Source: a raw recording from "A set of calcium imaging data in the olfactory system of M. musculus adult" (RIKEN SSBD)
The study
The authors use in vivo two-photon GCaMP imaging in adult mice at several levels of the olfactory system (sensory neuron cell bodies, their axon terminals in glomeruli, mitral/tufted cells) to compare activity during nasal airflow and during odors at several dilutions.

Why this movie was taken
It is one of several odor recordings; amyl acetate, valeraldehyde and benzaldehyde, all 1:1000, are listed together. The mouse is anesthetized. GCaMP6f (brighter when calcium rises) is in mitral/tufted cells, inferred to be their dendrites in glomeruli. Odor and dilution are inferred from the label 'Aa1000'. Odor timing is unknown, and there is no breathing trace. Both panels show the same 509 x 32 µm strip, 0.66 µm per pixel. Top: fluorescence in gray, fixed contrast, lightly smoothed. Bottom: dF/F against the mean of 1-6 s, blurred by 4 µm: black no change, red +30%, yellow +80%, white +150% or more, blue -25%, cyan -50%. Detector offset is not subtracted. 478 frames, 0.084 s apart, each the mean of 2 scans, cover 0.0 to 39.9 s. Motion and bleaching are not corrected. The recording was not chosen for its content and may be uneventful.

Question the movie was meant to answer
Does fluorescence in this strip change during the recording, and if so where, when and in which direction?

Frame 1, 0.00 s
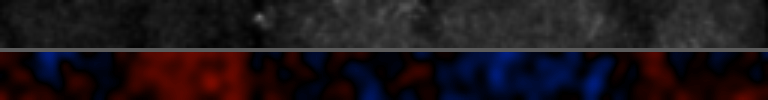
Mitral and tufted cells, the output neurons of the olfactory bulb, each send an apical dendrite into a glomerulus, where it branches into a tuft and receives glutamate from sensory axons that all carry the same odorant receptor. Periglomerular and short-axon cells inhibit those tufts and the axon terminals, so a glomerulus can be excited, suppressed or left alone. Depolarisation lets calcium into the tufts, and GCaMP6f reports it with a lag of a fraction of a second. Airflow can also drive bulb activity at the breathing rhythm, through mechanosensitive sensory neurons and ambient odor. Amyl acetate, the inferred odor, should add its own pattern, and the recording tests which glomeruli change and in which direction.

At this moment the tufts show resting fluorescence with modest, regional fluctuations. Textured neuropil forms several patches separated by darker gaps, probably glomeruli and their borders. The dimmest domain, about 80 µm wide, the size of a glomerulus, lies between a dim end domain and a bright landmark spot and sits about 10% above its 1–6 s mean, while a brighter domain further along sits slightly below its own. Because each shifts largely as a unit, shared input to sister tufts, spontaneous or breathing-linked, is a plausible cause. A single frame cannot exclude noise or slight movement, and nothing here identifies an odor response.

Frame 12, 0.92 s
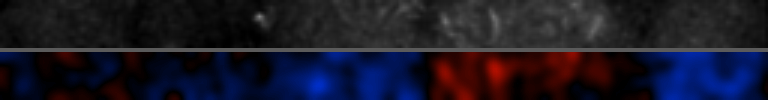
The tufts of one glomerulus fire a brief, shared calcium transient. Starting near their 1–6 s mean at 0.25 s, they rise to about +27% at 0.33 s, peak for a single frame near +40% at 0.42 s, are back to +25% at 0.50 s and remain only weakly elevated, at about +7–11%, from 0.67 to 0.92 s. The rise fills a domain about 115 µm wide and stops at its borders, while thin dendritic branches inside brighten along with the neuropil. The bright spot at a nearby border stays in place, so lateral movement is unlikely to explain it.

A burst of sensory glutamate probably drove sister tufts together; in other work, glutamate spillover and dendritic gap junctions help synchronise them. The quick fall suggests that input ended, perhaps helped by local inhibition. A single breath could produce such a pulse, but one pulse shows no rhythm.

The dimmest domain loses its earlier elevation, and two neighbours of the bursting glomerulus end about 10% below their means. That could be lateral inhibition, or simply a lull relative to a baseline that includes later transients.

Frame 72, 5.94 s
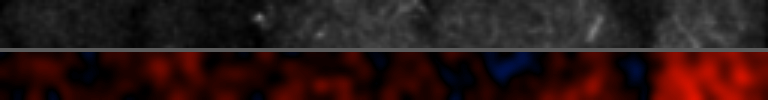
The glomeruli remain spontaneously active on two timescales, and none shows a sustained response yet. Single glomeruli fire brief bursts of their own. The one that burst earlier rises again to about +23% at 3.26 s, the one beside the landmark spot to about +15% at 2.84 s, and the far-end one to about +26% at 4.93 s and +19% at 5.94 s, with a dip to about −13% between. Fine processes brighten inside the far-end glomerulus while the tissue shifts by no more than about 0.7 µm, so its tufts probably gained calcium rather than moved.

Beneath these bursts a weak ripple, about ±5% at close to 2.9 cycles per second, runs nearly in phase through the dimmest domain and the glomerulus beside the landmark spot. Breathing in anesthetized rodents runs at 2–4 Hz (PMC7378796), so airflow probably gives these tufts a shared drive, while the larger bursts reflect input private to each glomerulus. At 4.93 s the far-end glomerulus, its neighbour and the one beside the spot rise together.

The far-end glomerulus also dips at 2.59 s without a burst in its neighbour, weakening lateral inhibition as the explanation for its earlier dip. Weak elevation across most domains at 5.94 s could be an odor onset or another passing fluctuation.

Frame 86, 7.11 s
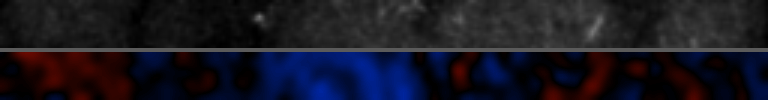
The mitral and tufted tufts return to fluctuating around baseline, so the weak elevation across most domains at 5.94 s was passing rather than the start of a sustained odor response. The far-end glomerulus falls to near its mean by 6.11 s, pulses again to about +16% at 6.27 s and subsides. The gap between its two pulses matches one cycle of the roughly 2.9 Hz ripple seen earlier, so successive breaths may have driven both. Its neighbour brightens as a unit by about 13% at 6.36 s, is near its mean by 6.52 s and about 10% below it by 6.86 s, as expected if shared input comes and goes.

The dim end domain makes its own small rise, about +14% at 7.02 s, just as the glomerulus beside the landmark spot sinks to about 10% below its mean by 7.11 s. Reduced input or local inhibition could explain that dip, though it remains small.

The tissue moves sideways by no more than about 0.7 µm, but single processes brighten or fade separately from their surroundings, so slight focal movement may still contribute to the smallest changes.

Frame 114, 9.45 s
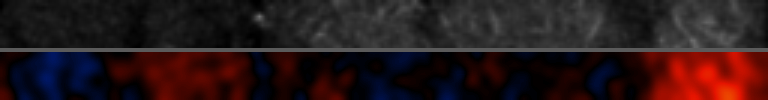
The glomeruli burst in turn, and the far-end one ends the interval on its strongest rise since 7.1 s, similar in size to its burst at 4.93 s. Its mitral and tufted tufts go from about 6% below their mean at 9.03 s to +24% at 9.45 s, as several long dendritic processes brighten with the surrounding neuropil. The rise fills the visible part of the glomerulus and stops at its border. Shared sensory glutamate therefore probably depolarised sister tufts. A focal shift could sharpen some processes but would not easily brighten only this domain.

Just before, from 9.12 to 9.28 s, its neighbour bursts to about +15–18% while the glomerulus beside the landmark spot lies about 5–11% below its mean, then returns to baseline as the far-end rise begins. At 7.69–7.77 s most of the glomeruli rise together by about 10–20%, and all have fallen back by 8.28 s. A strong breath could engage many glomeruli at once, on top of bursts that each receives alone.

The dim end domain rises by about 16% at 8.11 s and 11% at 8.86–8.95 s, then sits slightly below its mean by 9.45 s, when the domain next to it is weakly elevated. Whether the far-end rise begins an odor response or is another brief burst depends on whether it lasts.

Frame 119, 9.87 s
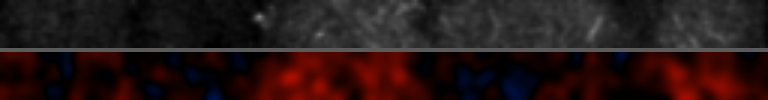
The far-end glomerulus ends its burst, so the rise at 9.45 s was not the start of a sustained odor response. Its mitral and tufted tufts peak at about +27% at 9.53 s, fall to +13% by 9.62 s and are near their mean at 9.70 s, before recovering to about +10% at 9.87 s. Sensory drive probably ended. The loss of nearly all the signal within 0.17 s is quick for GCaMP6f, but the first burst of the recording also lost about two thirds of its signal in that time.

The dendritic pattern inside this glomerulus stays the same through the fall, so a change of focus is not needed to explain it. Most other domains also dip by about 5% at 9.70 s and then recover, which suggests a shared trough, probably between breaths, added to the end of the far-end glomerulus's own input.

By 9.87 s the glomerulus beside the landmark spot reaches about +11% throughout, while its neighbour stays near baseline. This could be a new shared input to its tufts, but it has appeared in only one frame.

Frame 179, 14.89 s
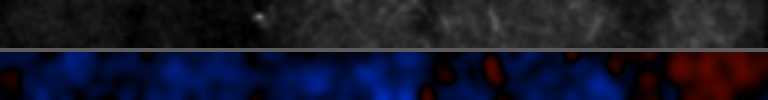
The glomeruli keep producing separate, short-lived calcium rises, and none enters a sustained odor response. The rise beside the landmark spot is gone by 10.03 s, so it was another passing input. The dim end domain then holds about +10% from 11.04 to 11.37 s, longer than most of these rises, while the far-end tufts reach about +20% at 11.20 s.

The main event is a run of three pulses in the far-end's neighbour, at 13.0, 13.4 and 13.7 s, each about +13–20% and spaced by roughly one cycle of the 2.9 Hz ripple. The glomerulus beside the landmark spot joins the first two but lies about 8–10% below its mean during the third, while the far-end tufts then sit about 10% below theirs. Breath after breath probably delivered input to the same sister tufts, with each glomerulus free to drop out. Local inhibition could explain the dips, but they are small and could be lulls.

The far-end tufts fire once more, to about +20% at 14.71 s, and are still weakly elevated at 14.89 s, when most other tufts are about 4–8% below their means. Reduced input, inhibition or gradual bleaching could contribute.

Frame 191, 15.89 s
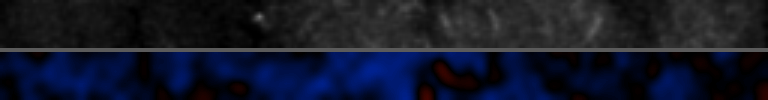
The glomeruli take turns in brief, small calcium rises, and none holds a sustained odor response. At 15.06 s the glomerulus beside the landmark spot rises by about 9% while the far-end tufts fall. The dim end domain reaches about +8% at 15.22 s. The domain next to it follows at 15.39 s with about +12% filling its width, consistent with input to one set of sister tufts, and is at baseline by 15.56 s. The far-end tufts sink to about 14% below their mean by 15.47 s, then recover, probably through a lull in input or inhibition.

Most domains are back at or above their means by 15.72 s, which weakens my earlier suggestion that bleaching caused the widespread dip at 14.89 s. At this stage all four brighter or more active glomeruli carry the shared ripple near 2.9 cycles per second, a plausible breathing rate, and the end domain hardly carries it. Airflow therefore probably modulates some glomeruli more than others.

By 15.89 s every domain lies slightly below its mean, by about 2–8%, so the tissue is in a shared trough.

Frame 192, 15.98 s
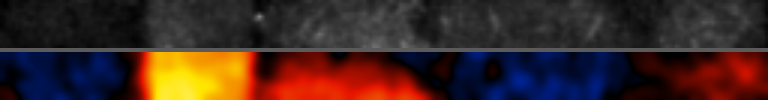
The mitral and tufted tufts of the glomerulus between the dim end domain and the landmark spot undergo the strongest calcium rise so far. In one 0.084 s step they go from slightly below their mean to roughly +55–85%, clearly brightening across the domain's full width and stopping at both borders. A synchronous volley of sensory glutamate probably depolarised these sister tufts enough to fire and admit calcium. Such a large, domain-bound rise is hard to explain by a focal shift, particularly as the landmark spot stays in place.

The glomerulus beside the spot rises together with it by about 20–40%, more on one side, and the far-end tufts rise by roughly 15–30%. The dim domain and the far-end's neighbour stay about 5–15% below their means, so input is selective, perhaps with local inhibition elsewhere.

This graded pattern is what an odor reaching the nose could produce, making it the best candidate onset yet. One frame cannot distinguish that from a strong breath-linked burst; persistence or repetition would help.

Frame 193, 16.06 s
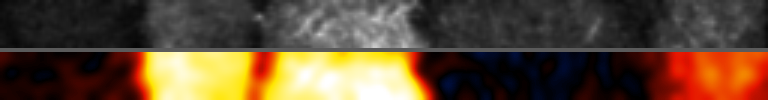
Two neighbouring glomeruli are now strongly recruited, one slightly ahead of the other. The tufts that led at 15.98 s climb further, to roughly +90–130%. The glomerulus beside the landmark spot jumps from about +20–40% to +90–150% in one 0.084 s step, overtaking them as its branching processes brighten with the neuropil. The gap between the two rises much less, and the landmark spot stays in place, so calcium entry into two separate sets of sister tufts explains this far better than movement.

The far-end tufts reach about +30–50%, while the domain between them and the active pair stays near baseline. Such sharp selectivity probably reflects receptor-specific sensory input; the staggered rise could reflect different input strength or receptor sensitivity. The amplitude far exceeds every earlier burst, making odor onset the more likely reading, though persistence is untested.

The two domains that were below their means have moved back toward baseline, which weakens my suggestion of local inhibition there.

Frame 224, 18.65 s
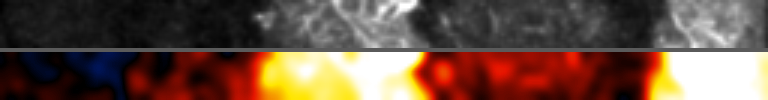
The glomeruli enter a sustained response lasting over 2.5 s, far longer than any earlier burst or GCaMP6f decay alone, so odor arrival around 15.9–16.0 s is now the likely explanation. The same strip given benzaldehyde in another recording also starts its response at 15.98 s, which supports a common delivery time.

The response is pulsed at nearly 2.9 cycles per second, as expected if each breath brings a fresh sample of odor to the sensory neurons. The leading glomerulus peaks near +125% at 16.30 s, and then each pulse is weaker: about +95%, +80%, +65%, +55% and finally +25% near 18.7 s. The one beside the landmark spot drops to about +80% between its first breaths, then exceeds +150% at each pulse and falls to about +120–130% between them. The far-end tufts build more slowly, reaching +150% by about 17.4 s, while their neighbour joins at 16.47 s and pulses to about +30–40%.

Because other glomeruli stay strongly active as the leader fades, the odor has probably not gone. Adaptation is the likelier reason; in other work, stronger odor turned steady breath-by-breath glutamate input into rapidly adapting input in some glomeruli (PMC8059884). Local inhibition could add to it. The dim end domain falls by at most about 9%, too little to show inhibition securely.

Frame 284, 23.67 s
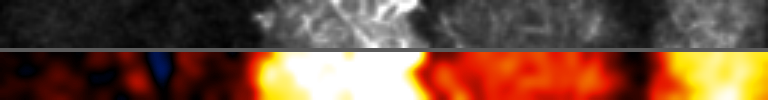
The odor response continues, breath by breath, but shifts in balance between glomeruli. Four glomeruli pulse at about 2.9 cycles per second. The far-end tufts decline gradually from above +150% to an average near +105%, swinging between about +75% and +120% by 23.5 s. Their neighbour slowly gains, from pulse peaks of about +35% to +50–55% at 20.98 and 22.66 s, then slips back somewhat. The glomerulus beside the landmark spot still reaches about +150% on most breaths, but the troughs between deepen from about +120% to +85%. Less calcium therefore accumulates from one breath to the next, as expected if sensory drive weakens or inhibition grows.

The leading glomerulus is not silent. Its tufts still rise by about 15–25% with many breaths and return to baseline between them, so each breath still excites them, much more weakly than at first. Adaptation of their sensory axons, or inhibition of the terminals, would fit this.

The far-end tufts peak about 0.1 s before the glomerulus beside the landmark spot, and their neighbour peaks about 0.05 s after it, so the same breath reaches different glomeruli's output at different phases. The dim end domain averages only a few percent below its mean, with little rhythm, so inhibition there remains uncertain.

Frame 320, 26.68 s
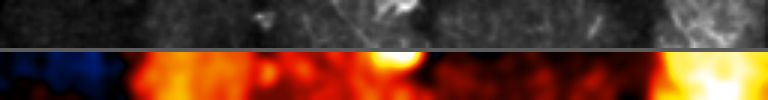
The glomerulus beside the landmark spot abruptly loses most of its odor response, and within about half a second the leading glomerulus is driven again. Until 26.1 s the first set of mitral and tufted tufts pulses at about 2.9 cycles per second, from near +145% down to about +80–100%, as expected if each breath renews its sensory input. From 26.17 s its pulses fail: it drops to about +60% by 26.25 s, makes one weak pulse, and is near +35% at 26.67 s, as expected if odor-driven input stopped and GCaMP6f decayed. Bright dendrites at its far border stay high, perhaps from cells that keep firing or clear calcium slowly.

In other recordings of this strip, responses to benzaldehyde and valeraldehyde also collapse just after 26 s. The odor was therefore probably on from about 16 to 26 s here too.

The leading tufts go from about −10% at 26.17 s to +18% at 26.58 s and +50% at 26.67 s, after the odor's probable end. Release from inhibition, or recovery of their sensory axons from adaptation as odor thins, could explain this. Before the collapse both glomeruli pulsed together on many breaths, so simple reciprocal inhibition fits poorly.

The far-end tufts keep pulsing between about +75% and +130%, so the loss is not shared by every glomerulus; their neighbour fades to about +10%.

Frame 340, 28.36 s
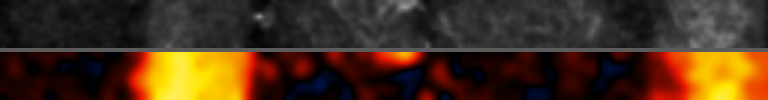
With the odor probably withdrawn, the leading glomerulus rebounds breath by breath as the others fade. Its mitral and tufted tufts pulse at about 2.9 cycles per second, and successive peaks grow from about +50% at 26.67 s to +74%, +80%, +85% and +90% at 28.09 s, while the troughs rise from about +20% to +45%. Each breath therefore still excites these tufts, and more strongly than the last. The glomerulus beside the landmark spot shows the reverse: its residual pulses shrink from about +40% to +25%, and it is near baseline at 28.36 s. Its bright far-border dendrites fade more slowly, halving in roughly 0.8 s, which suggests lingering firing or slow calcium clearance.

The far-end tufts still pulse to about +100–125% until 28.1 s, then fall to about +50–60%. The dim end domain stays within about 8% of its mean, with no clear recovery from inhibition.

The leader's sensory neurons, perhaps the most sensitive since they drove the first strong rise, may be recovering from adaptation or depolarisation block as odor thins. Release from inhibition is an alternative. In other work some glomerular-layer interneurons respond to odor offset (PMC3578271), so an offset signal in this circuit is possible. Weak pulses in the other glomeruli on the same breaths argue against simple reciprocal inhibition.

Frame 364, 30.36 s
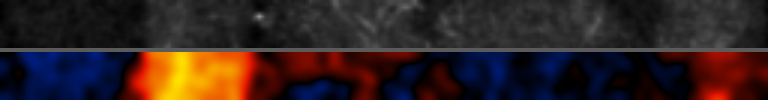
Activity narrows to essentially one glomerulus. The far-end mitral and tufted tufts lose their drive over successive breaths, with pulse peaks falling from about +65% at 29.09 s to +60%, +50% and +28% at 30.18 s, and a trough near +10% at 30.36 s. Loss of sensory drive, with GCaMP6f decay between breaths, can explain this. The leading glomerulus does not change alongside it, so a field-wide focal shift is unlikely to be the main cause.

The leader's tufts have reached a plateau. They swing on every breath between about +50% and +95%, at about 2.9 cycles per second, with no net decline. Calcium left over from the odor would only fall, so excitation must be renewed on each cycle. That fits breath-linked sensory input, perhaps from odor lingering on sensitive receptors or from airflow acting on terminals released from adaptation. Firing sustained by the circuit alone would not by itself keep this rhythm.

The bright far-border dendrites beside the landmark spot finally fade to near baseline. The dim end domain fluctuates from about +10% to −9%, ending low while the leader stays active, so release from inhibition does not tie the two together.

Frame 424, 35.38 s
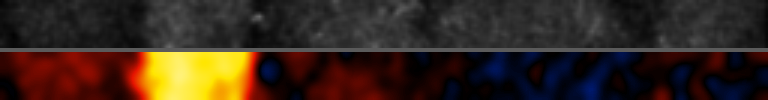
The leading glomerulus stays active almost alone for five more seconds, driven afresh about 2.9 times each second. Its mitral and tufted tufts rise to about +85–100% and fall to about +40–65% on every cycle, across the whole domain and without returning to baseline. The average level scarcely changes. Slow calcium clearance would only decline, so each cycle must bring new excitation, probably breath-linked sensory input. The swing is about four times the weak ripple these same tufts carried before the odor, so a drive that was already present may now act on sensitised or less inhibited tufts or terminals, or act together with residual odor.

The far-end tufts give a few last, shrinking pulses, about +26% at 31.18 s and +15% by 32.5 s, then stay near baseline apart from one rise of about 19% at 34.61 s. The glomerulus beside the landmark spot and the far-end's neighbour ripple weakly at the same rate, which supports a common rhythm, although no breathing trace confirms it.

Residual odor on the most sensitive receptors would explain why only the leader persists. The dim end domain reaches about +14% at 35.28 s, weakening bleaching as the cause of its dips.

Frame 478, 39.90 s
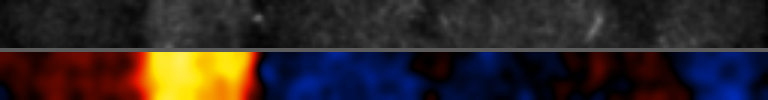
The leading glomerulus is still excited when the recording ends, about 24 s after the inferred odor arrival. Its mitral and tufted tufts keep swinging on every cycle at about 2.9 per second, and the pulses decline only slowly, from peaks near +88% at 36.03 s to about +75% at the end, with troughs mostly between +35% and +55%. Rebuilding calcium across the whole domain several times a second requires fresh excitation, probably from breath-linked input to its sensory axons. The slow decline fits odor clearing from the nose, or a gradually fading after-effect in the terminals or tufts.

The other glomeruli show small fluctuations. The far-end's neighbour reaches about +16% at 36.37 s, then sits about 10% below its mean at 37.62 s alongside the glomerulus beside the landmark spot, at a trough in the leader's cycle. The far-end tufts fall about 10–15% below their mean between 38.2 and 38.7 s. The dim end domain then fires its largest transient of the recording, about +25% at 39.54 s, filling the domain and half gone by 39.71 s. Private bursts like those before the odor have therefore resumed.

Odor lingering on sensitive receptors, a lasting change in those axons' output, and reduced inhibition of them all remain possible causes of the leader's persistence.

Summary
Mitral and tufted cells branch into glomerular tufts, where sensory axons sharing one odorant receptor excite them and local interneurons inhibit them; GCaMP6f reports the resulting calcium. From 0 to about 15.9 s, individual glomeruli produced brief bursts, up to about +40%, over a weak shared ripple near 2.9 cycles per second. At 15.98 s the tufts between the dim end domain and the landmark spot jumped to about +70%. The glomerulus beside the spot followed at 16.06 s, and the far-end tufts reached +150% by about 17.4 s. All pulsed near 2.9 Hz. The leader's pulses shrank to about +25% by 18.7 s while the others stayed strong. The glomerulus beside the spot collapsed from 26.17 s and the far-end tufts faded from 28 to 32 s. The leader recovered from 26.6 s, reached peaks near +95% by 29 s and still pulsed between about +40% and +75% at the end. Odor delivery from about 16 to 26 s is inferred.

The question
Yes: fluorescence changes strongly, and the movie shows where, when and in which direction. Three glomeruli rise from about 16 s: the leader (15.98 s), the one beside the landmark spot (16.06 s) and the far-end one (weak at 15.98 s, strong from 16.4 s). The far-end's neighbour joins at 16.47 s and peaks near +55% at 22.66 s. Decreases are small, usually under 15%, and not securely inhibition; the dim end domain averages only about 2% below its mean from 16 to 26 s. Recordings of the same strip with benzaldehyde and valeraldehyde also begin responses at about 16 s and lose their strongest ones just after 26 s, with different sets of glomeruli, so odor is the likely cause here. Delivery times and breathing were still not recorded in this movie. Lateral movement stays near 0.7 µm or less, though slight focal change could affect the smallest signals. Responses above +150% are clipped, and without offset subtraction, dF/F amplitudes are hard to compare between glomeruli.

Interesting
1. The first glomerulus recruited fades during the odor, then rebounds within about half a second of the others' collapse and outlasts them by more than 10 s. Its receptors may be the most sensitive, adapting or causing depolarisation block at high odor and recovering as it thins; release from inhibition is an alternative. In other work, higher concentration made glutamate input to some glomeruli adapt strongly (PMC8059884). The same glomerulus showed no such after-response to benzaldehyde, so it depends on the odor. The time course is clear, the cause uncertain. Test with a dilution series, logged odor concentration and imaging of the sensory axon terminals.

2. Dendrites at the far border of the glomerulus beside the landmark spot remain near or above +100% at 26.7 s while most of its tufts have dropped to about +35% or less, and then halve in about 0.8 s. They may belong to a distinct cell type, such as external tufted cells, or to another glomerulus. I am moderately sure they differ. Test with sparse labelling, volumetric imaging and single-cell recording.

3. The active glomeruli follow one rhythm near 2.9 Hz before, during and after the odor, within the 2–4 Hz range of breathing in anesthetized rodents (PMC7378796). In the leader the swing is about four times larger after the odor than before it, while the dim end domain hardly follows, so movement alone does not explain it. I am confident in the rhythm and fairly confident that breathing causes it. Test with a breathing trace, motion correction and controlled nasal airflow.

